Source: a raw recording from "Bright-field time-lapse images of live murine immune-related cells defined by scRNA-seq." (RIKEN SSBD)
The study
Single live mouse cells were filmed in bright field, then isolated by an automated cell picker and profiled by single-cell RNA sequencing, which gave each cell its type. One set covers three cell lines (T cell, leukemia, hematopoietic progenitor), the other primary blood mononuclear cells.

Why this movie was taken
It is one of many single-cell recordings pairing images with a sequencing-defined type. This cell was assigned to the leukemia line; the three lines were apparently imaged as a mixture (inferred from the file name). Greyscale transmitted light, Nikon Ti2-E, 20x objective, one focal plane; brightness is optical contrast and depends on focus, with no reporter. 30 frames, 1 min apart, 0 to 29 min. The field is a 32 x 32 µm crop, enlarged 4x to 0.08 µm per pixel, with one fixed contrast and no frames dropped or averaged. The crop appears to be re-centred on the cell (inferred), so travel cannot be read and surroundings may shift. Any other cell in view is of unknown type. No treatment or stimulus is recorded; medium, temperature and substrate are unknown. The recording was not chosen for any event.

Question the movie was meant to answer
No specific question is recorded; what do this cell's outline, surface and internal texture look like over 29 min, and do they change?

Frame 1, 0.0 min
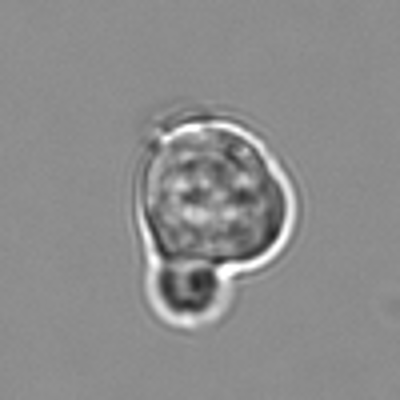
This is a single mouse leukemia-line cell, identified afterwards by its transcriptome. Its main body is about 12 µm across, and its refractile edge and mottled interior suggest that the plasma membrane still encloses dense contents. In blood-lineage cells of this kind a large nucleus usually fills most of the volume, surrounded by a thin rim of cytoplasm with mitochondria and vesicles. The coarse patches here probably combine chromatin, nucleoli and overlying organelles, which bright field cannot separate. Beneath the membrane, an actomyosin cortex normally sets tension: an even cortex keeps the cell round, while local weakening or polarised contraction produces blebs, ruffles or a uropod.

The cell is already asymmetric. Its flank bulges on one side, a tiny projection marks the opposite shoulder, and a dense rounded knob about 5 µm wide sits at one end. The outer contour runs smoothly into the knob on one side, yet a boundary separates the two. One frame cannot exclude an apoptotic fragment or a small adherent cell. A uropod, the organelle-bearing rear of a polarised leukocyte, is the likelier reading, because two of three other cells of this line filmed the same way also carry one persistent dense knob. With no stimulus recorded, the movie follows spontaneous behaviour: whether the knob moves with the cell, exchanges contents with it or detaches, and whether the cortex and interior remodel.

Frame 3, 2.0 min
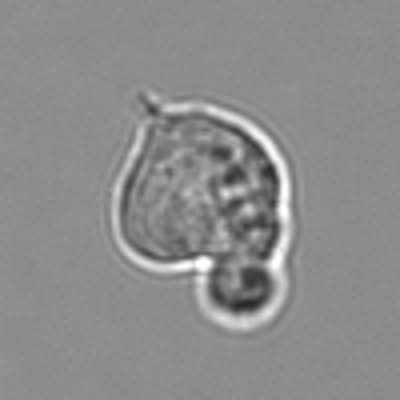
The cell is actively remodelling its surface, and its contents shift within a minute. By 1 min the flank bulge has become a rounded lobe about 6 µm wide behind a clear constriction, while the opposite side is flattened and angular. By 2 min that lobe has been absorbed, and a broad, smooth bulge occupies the other flank. Such speed fits actomyosin contraction driving cytoplasm toward weaker cortex, which is then reinforced and pulled back. The lobe was granular, so it was not simply a clear, organelle-free bleb. Rolling about the knob could explain part of the switch in sides, but not the lobe's transient neck.

The coarse granules now lie mainly on the side adjoining the knob, leaving the new bulge finely textured, possibly an early front-rear polarity. The knob stays attached and keeps its dense interior, which fits either a stable uropod or an adherent body. The shoulder projection now stands out as a short spike, perhaps a retraction fibre. Apoptotic blebbing remains possible.

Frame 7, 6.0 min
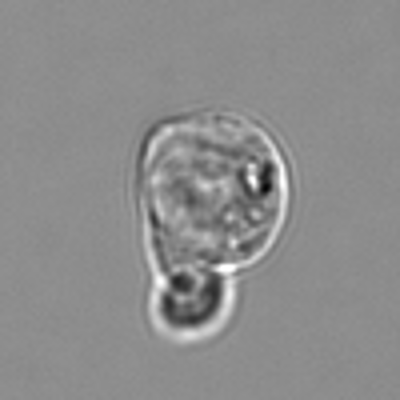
The cell keeps cycling its cortex, rounding up and then pushing out new surface at the end opposite the knob. The spike is gone by 3 min, when a pinched spot on the flank borders a fresh bulge. By 4 min the body is a nearly smooth oval, as if cortical tension had evened out. At 5 min a frill of short projections crowns the end away from the knob, and by 6 min a smooth, faint-edged cap has replaced it. Probably actin-driven ruffles or small blebs merged or were reabsorbed there. The body's weaker edge at 6 min may mean thinning, or a tilt out of focus, though the knob stays crisp.

The dark granules gather along one flank by 5 min, then mostly into one compact cluster, perhaps vesicles or mitochondria displaced around the nucleus. The knob keeps its size and dense core. A line crosses its neck at 4 to 5 min, but at 3 and 6 min one flank of the body runs straight into the knob without a step. The line may therefore be a membrane fold or the edge of the cell body, and the shared outline fits a uropod better than a separate cell. The body has not visibly shrunk or fragmented, which weakens the case for apoptosis.

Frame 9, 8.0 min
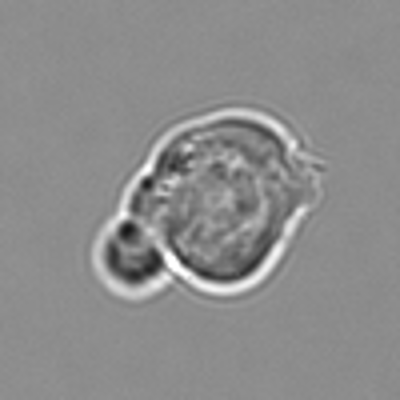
The cell now polarises clearly, throwing a large protrusion from the end away from the knob and then pulling most of it back. At 7 min this sheet or cluster of ruffles reaches about 5 µm beyond the body, which has stretched into an oval; its blur suggests it lifts out of the focal plane. By 8 min only a thin frill with fine spikes remains, and the body is rounder. This probably reflects actin polymerisation at a front, then retraction by myosin, perhaps because the sheet gained no firm grip.

The dark granules now lie toward the knob, around a rounded central region that is probably the nucleus, so the cell has a granule-rich rear and a ruffling front. They crossed the body within a minute, so rolling likely contributed along with internal flow.

The knob keeps its dense core, including a round dark body about 1.5-2 µm wide at its neck. A bright edge separates part of it from the body by 8 min, but it fades halfway across, and the granule-rich rear pouch runs on into the knob. A cleft beside a uropod would look like this, with the ruffling front opposite, as in other polarised leukocytes (PMC2808253), although a partly overlapping body is not ruled out. Such organised, reversible protrusion further weakens the apoptotic reading.

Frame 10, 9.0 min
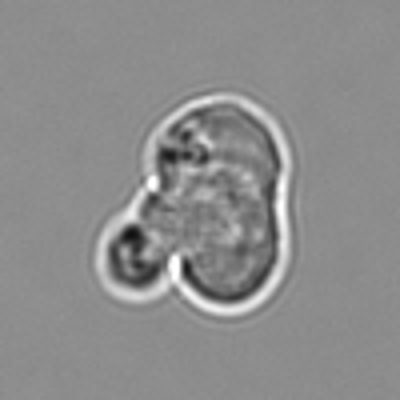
The cell has withdrawn its front and redirected its contents sideways. The spiky frill is gone, leaving a smooth, slightly indented edge, while the body has lengthened to about 16 µm across the old knob-to-front axis. Contraction around the middle probably squeezed cytoplasm into two lobes, since a sharp pinch marks the knob-side flank and a shallow dip lies opposite. The lobe beyond the pinch holds the dark granules, now in a tight cluster, beside finely textured cytoplasm. The coarsely mottled region, probably the nucleus, fills the middle and extends toward the other lobe. A shallow waist formed within a minute suggests shape change rather than division, as no chromosomes or spindle are discernible.

The knob now meets the body through a broad neck with no visible dividing line, beside a deep cleft. Finely textured cytoplasm runs straight through this neck, which supports a uropod-like extension of the same cell, although overlap in projection could hide a boundary.

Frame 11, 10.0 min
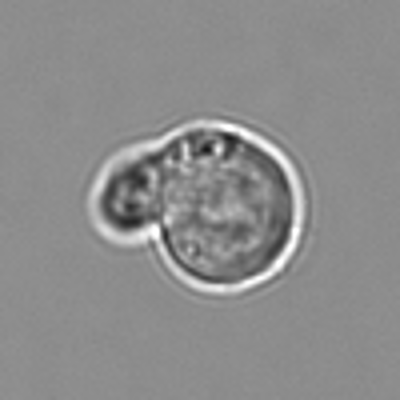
The cell has undone its waist and rounded up, showing that the two-lobed shape was a reversible contraction; a cytokinetic furrow would normally keep closing. The body shortened within a minute from about 16 µm to a nearly circular 11-12 µm, losing both the pinch and the opposite dip. Probably the constricting cortical band relaxed and tension evened out around the membrane, letting cytoplasm flow back from the granule-bearing lobe.

The granules now lie flattened in a row beneath the membrane, as if the mottled central mass, probably the nucleus, fills most of the body and crowds them into a thin peripheral space. Knob and granules have shifted in the same direction around the body, each by roughly 30 degrees, so a partial roll of the whole cell explains much of their displacement.

The knob keeps its dense core but has broadened by about 1 µm, and one flank still runs smoothly into the body. The faint line at its base may therefore be a fold, although it leaves a separate body possible. The fast, smooth recovery again argues against apoptotic breakup.

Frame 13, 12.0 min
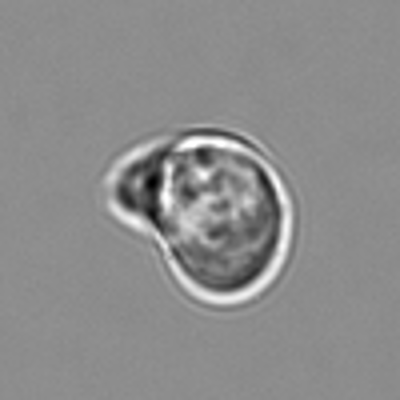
The cell leaves its rounded state by loosening one flank and then drawing into an egg shape. At 11 min the side beyond the knob has a thin, faint edge with one bright point on it, while the opposite side flattens. Probably the cortex or cell thickness changed unevenly there, though tilt could also weaken the edge. By 12 min that flank is firmly outlined and the body tapers away from the knob, about 13-14 by 10 µm. A thin dark crescent now lies outside a bright inner edge at the end near the knob. That reversed edge contrast suggests the margin there has lifted out of the focal plane, though a low ruffle is possible.

At 11 min the granules form a stream beneath the membrane that reaches the base of the knob, with no visible barrier. By 12 min coarser patches lie scattered over the body, consistent with flow, rolling or a new focal level.

The knob looks smaller and nearly continuous with the body at 11 min, then becomes a broad-based cone behind a sharp bright boundary. This boundary joins the reversed edge of the lifted margin, so it more likely marks the body tilting over the base of a uropod than a wall between two cells.

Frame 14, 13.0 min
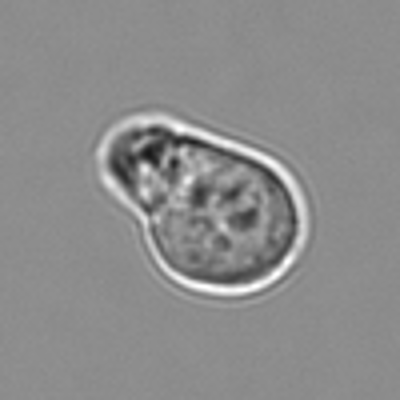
The cell now takes on a pear-like "hand-mirror" shape, with the knob and body drawn out along one axis of about 18 µm. The bright boundary that separated them at 12 min is gone. One flank runs almost straight from knob to body, leaving only a shallow notch on the other, and the knob has widened to about 6 µm. Coarse dark and bright granules, lined up beneath the membrane next to the knob at 10 to 11 min, now fill the knob and its neck, while the main body is smoother. In migrating leukocytes, a uropod carries organelles behind the nucleus; endo-lysosomes, for example, gather there in T cells (PMC13503823). The layout here matches, probably with cortical contraction pushing cytoplasm into the rear.

This apparent passage of granules into the knob is good evidence that the knob shares the cell's cytoplasm. A second body overlapping in projection is hard to exclude from one focal plane, but is less likely.

Several discrete dark patches, about 1-2 µm wide, now stand out in the body. They could be nucleoli or clumped heterochromatin in a nucleus brought into focus, or overlying organelles, rather than newly formed structures. The thin crescent has also disappeared, so it was transient.

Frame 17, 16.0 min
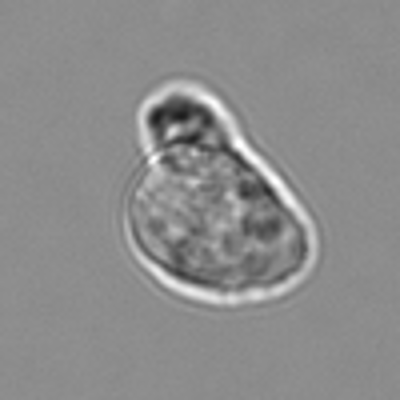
The cell throws out its clearest leading edge so far and then withdraws it, repeating the cycle seen at 7 to 8 min. At 14 min a thin, granule-free sheet reaches about 6 µm beyond the rounded main body, on the side away from the knob, and fine ribs converge on its pointed tip. This is most likely a lamellipodium driven by branched actin, its ribs being actin bundles or folds. By 15 min it is gone, leaving a small ruffled patch farther around the front. The patch has shifted about 60 degrees while the knob has turned about 30, so rolling alone does not explain its new place. By 16 min the front is smooth and one flank nearly straight, probably because contraction outpaced weak adhesion.

At 14 min the knob, packed with dark contents, sits behind the front like a uropod. Its neck is as broad as the knob itself and carries no dividing line. By 16 min a sharp dark arc closes the body's contour across its base. Because the base was open two minutes earlier, the arc is probably a fold or the body's edge seen through overlap. The body's dark patches persist but shift, so chromatin or overlying organelles remain possible.

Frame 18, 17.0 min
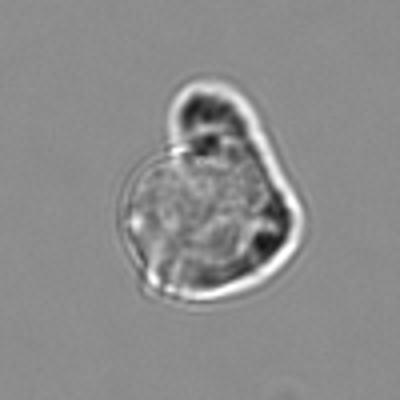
The cell is turning its polarity sideways, spreading a thin, finely textured flank on one side while packing dense contents into the opposite corner. The spreading flank now has only a faint edge, with a few bright points and short ribs toward the end away from the knob. These are probably small ruffles or membrane folds where actin pushes a flattened margin outward, though tilt or focus could also weaken the edge. The opposite flank stays thick and strongly refractile, running straight from the knob to a blunt corner, as expected if contraction holds it taut.

Two dark patches that lay inside this corner at 16 min are now darker and pressed beneath the membrane. They are therefore more likely cytoplasmic organelles or vesicles than nucleoli or chromatin.

The dark arc across the knob's base has broken up into a compact cluster in the neck beside a pale band. This favours a fold and a continuous, uropod-like knob, but overlap with an adherent body remains possible.

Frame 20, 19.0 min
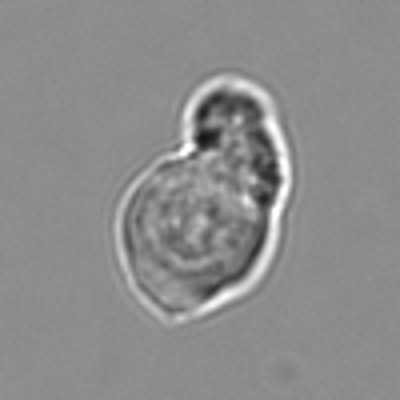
The cell has given up its sideways spread within a minute and re-polarised along the knob-to-front axis. By 18 min the faint flank has drawn back into a firm, refractile edge with curved lines inside it, probably membrane folding as the sheet retracted, and the blunt corner opposite has rounded off. By 19 min the cell, knob included, stretches to about 19-20 µm, tapering to a smooth-textured, granule-free tip.

The dark organelles stream from that corner toward the knob. The middle of their group lay about 10 µm from the knob's centre at 17 min, about 7 µm at 18 min and about 6 µm at 19 min, when they form a nearly continuous column along one flank into the knob's neck. A rounded region about 8-9 µm wide with a curved rim, probably the nucleus, sits ahead of them. Rearward cortical flow and contraction would sort contents this way, though rolling may contribute.

A thin arc still crosses the knob's base at 18 min, with a dense body about 2 µm wide on its body side. By 19 min the arc is gone, a similar dense body lies at the edge of the knob, and granular contents run through a broad neck. Contents that appear to pass the arc strengthen the uropod reading, although overlap is not ruled out.

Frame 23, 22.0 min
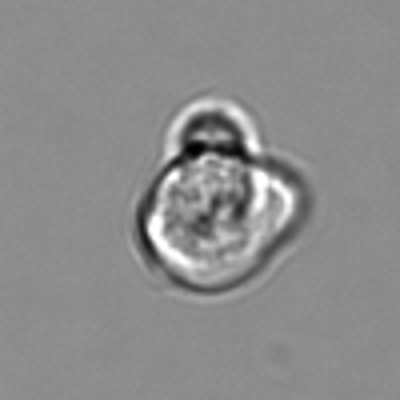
The cell retracts its pointed front and rounds up, apparently tipping out of the focal plane as it does so. By 20 min the tip is gone and the body has swung into a broad bean shape; at 21 min a small ruffle shows on the shoulder beside the knob. From tip to knob the cell shortens from about 20 to 15-16 µm, probably because cortical contraction outpaced front assembly and weak adhesion. By 22 min a new pouch about 3 µm deep bulges from the opposite flank, probably a bleb or ruffle.

The body's edge contrast inverts in two steps, along the ruffled flank at 21 min and around most of the body by 22 min, while the knob's does not, so the two now probably lie at different heights. The knob may be anchoring the cell while the body lifts or rocks.

At 20 min the dark organelles that had streamed along the flank are packed about 4 µm from the knob's centre, lining the knob and continuing through its neck, as expected for a uropod. The dark band at its base at 22 min appears together with the inverted edge, so tilt and overlap probably create it, and it need not be a cell boundary.

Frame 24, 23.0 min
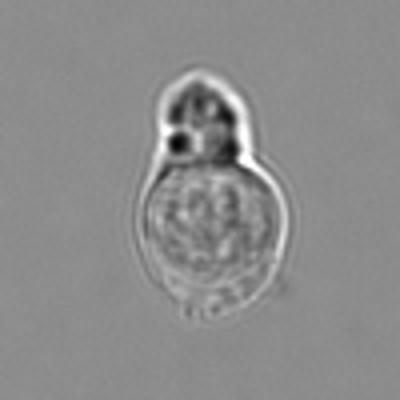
The cell re-extends along its knob-to-front axis and settles back towards the focal plane, recovering a front-nucleus-rear layout. It lengthens from about 16 to 20 µm within a minute, and the flank pouch is gone, so that bulge was transient. The body's edge contrast again matches the knob's, so part of the lengthening may be a tilted cell lying flat.

A round, mottled region about 10 µm wide, probably the nucleus, fills the body. Ahead of it a thin cap with a faint, finely beaded margin has formed, probably new actin-driven ruffles. Behind it the knob is now about 7 µm long and tapered, holding several separate dark bodies, including a round one nearly 2 µm across that could be a vesicle, lipid droplet or large granule.

The dark band at the knob's base has resolved largely into these bodies, and the outer membrane runs smoothly from knob to body. Both support an organelle-packed uropod, with the remaining curved boundary probably the rear of the nucleus, though an overlapping cell is not excluded.

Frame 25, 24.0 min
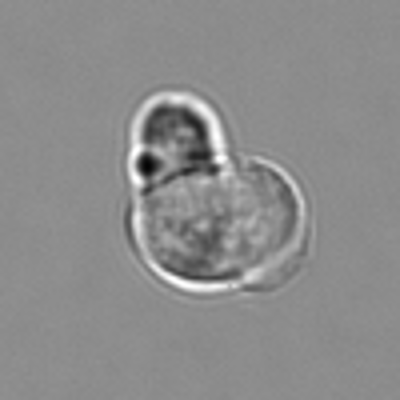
The cell has withdrawn its front cap and swung its mass sideways, breaking the front-nucleus-rear line-up of a minute ago. The beaded margin opposite the knob is now a smooth, refractile edge, while the body has widened from about 12 to 14 µm and bulges beyond one side of the knob, leaving a deep notch there. Probably contraction at the old front drove cytoplasm toward a softer flank, with some rotation about the neck. A thin, faint crescent outside the body's edge on the bulging side may be a new ruffle or low bleb.

The round nuclear outline is lost as mottling spreads through the body, so the nucleus may have deformed or left focus.

The knob's separate dark bodies have blurred together, but the round one persists, now pressed against the neck membrane, as a discrete vesicle or granule would be. A sharp dark line again crosses the base, with that granule on the knob's side. This could be a fold, the nuclear rear or a cell boundary, so the uropod reading remains favoured but unproven.

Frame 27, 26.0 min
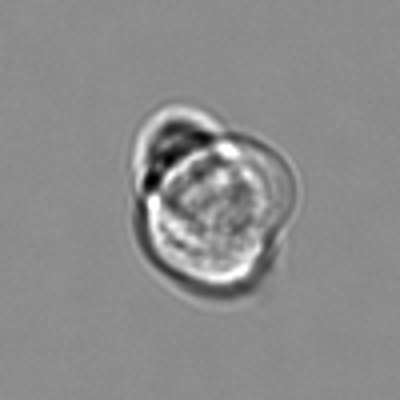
The cell extends briefly, then tips and rounds while pushing a smooth lobe from the flank beside the knob. At 25 min it lengthens from about 16 to 18-19 µm, tapering to a small ruffled tip opposite the knob, while the earlier crescent gives way to a thin, pale hood on the knob-side shoulder. By 26 min the tip is gone, and a finely textured, granule-free lobe about 2-3 µm deep occupies that shoulder. Its smooth outline suggests a bleb inflated where cortex weakened as contraction raised internal pressure, though a lamella seen edge-on is possible.

The body's edge contrast has inverted again while the knob's has not, repeating the tilt of 22 min, so some of the knob's apparent shortening is probably overlap by the body.

The round granule stays on the knob's side of the neck. A bright rim now crosses the knob's base and, more faintly, the lobe's base. It may therefore mark the nucleus or dense cell body, so it need not be a boundary between two cells, but it leaves the uropod reading unproven.

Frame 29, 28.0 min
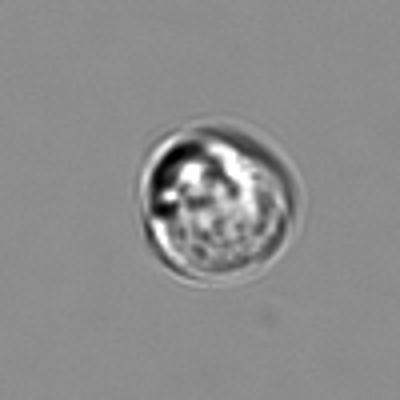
The cell blebs on both sides of the knob, then rounds up within a minute. By 27 min the shoulder lobe has widened to about 4 µm and filled with finely granular cytoplasm, while a clear, smooth dome about 2-3 µm deep has appeared across the neck. The old body edge still shows beneath this dome, as expected if membrane lifts off its cortex under contractile pressure. That strengthens the bleb reading of the shoulder lobe, though overlap or folds remain possible.

By 28 min both lobes are gone and the outline is nearly circular, about 12-13 µm across. Probably new cortex formed under the blebs and contracted, as known in other blebbing cells.

The knob no longer projects; its dark contents form a crescent inside the outline. This could be a uropod drawn in, but its rim still has the opposite edge contrast from most of the body, so a knob tipped above or below the body is equally plausible. An overlapping adherent cell is not excluded.

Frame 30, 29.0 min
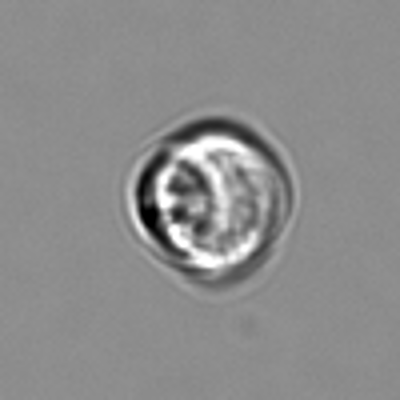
The cell stays compact but is no longer evenly round: its outline has become broader and angular, about 13 by 14 µm, probably through uneven cortical tension, a slight flattening or further tilt. A faint, granule-free margin lies outside the dense contents on the flanks away from the knob, with fine concentric lines on one side. These could be low ruffles or folds, though defocus also broadens edges.

The knob reappears as a shallow bulge, its contour meeting the body's at two shallow corners. A bright arc inside the body seems to complete the knob's outline around coarse dark contents. Most of the body's rim still has reversed edge contrast while the knob's does not, so the knob probably lies tipped above or below the body rather than drawn in at 28 min. A uropod seen nearly end-on would look like this, so the arc does not call for a second cell; an overlapping body or the nuclear edge could look similar.

Over 29 min the cell repeatedly protruded, blebbed, tilted and rounded, with no division or apoptotic fragmentation visible. The knob never detached, and organelles appeared to pass into it from the body, so it is probably the cell's uropod, although no label proves it.

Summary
This leukemia-line cell spontaneously and repeatedly remodels its surface while keeping one dense knob, probably its uropod. Its reshaping probably reflects competition between actin-driven protrusion, myosin contraction and local weakening of the cortex; none of these was labelled. From a rounded body with a knob at 0 min, it pushed out and reabsorbed a flank lobe by 2 min. A ruffled front appeared at 7 min and shrank by 8 min. A waist formed at 9 min and relaxed by 10 min, so it was not division. From 13 min the cell often lay along one axis, with dark organelles in or near the knob, a mottled, probably nuclear region ahead, and transient fronts opposite: a ribbed sheet at 14 min, a tapered tip at 19 min and a beaded cap at 23 min. From 17 to 20 min dark organelles streamed along one flank to the knob. Bleb-like lobes came and went at 26 to 28 min. The cell ended compact and apparently tilted at 29 min. It neither divided nor visibly fragmented, arguing against overt apoptosis.

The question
The movie answers most of it. The cell's outline and surface change from minute to minute: the cell is round with a knob at 0 min, two-lobed at 9, egg-shaped with a nearly straight flank at 16, elongated with a beaded front at 23, and compact at 29. Its surface alternates between smooth edges, ruffles and bleb-like lobes. Its interior is coarsely mottled, with dark organelles that scatter, cluster and often gather toward the knob. Those internal changes are less certain where rolling and focus also alter texture, especially at 22 and from 26 to 29 min. The movie does not identify the organelles or prove the knob's identity. Re-centring hides travel; a faint speck in view from 18 to 29 min ends only about 5 µm nearer, so if it is fixed to the dish the cell made little net progress.

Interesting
1. The knob is probably a uropod rather than an attached cell. It never detached, its neck was open at 9, 13, 14 and 19 min, and organelles appeared to enter it at 10 to 13 and 17 to 20 min. Two of three other cells of this line filmed the same way carry a similar single knob, with ruffles mostly on the far side; the third stays round without one. A T-cell-line cell showed no such knob, and a progenitor cell made only transient ones. Other leukemia cells also polarise spontaneously in culture, with uropod markers at the rear (chronic lymphocytic leukemia, PMC7010256). Lines across the base mostly come with tilt or folding. Confidence is moderate to high; a membrane dye with z-stacks, plus CD44 or phosphorylated ERM, would decide, and a doublet check of the transcriptome is a cheap control.

2. Fronts often form opposite the knob but collapse within about one or two minutes, suggesting polarity without lasting grip. I am confident of the collapse, but not of its cause. Compare adhesive and non-adhesive coatings, with Arp2/3 or myosin inhibitors and faster imaging.

3. The body's edge contrast inverts around most of its rim at 22 min and again from 26 to 29 min while the knob's stays essentially unchanged, so the body may rock about an anchored knob. Another knobbed cell of this line does the same briefly. Confidence is moderate to high for a height difference, low for anchoring. Z-stacks with interference reflection imaging would test it.

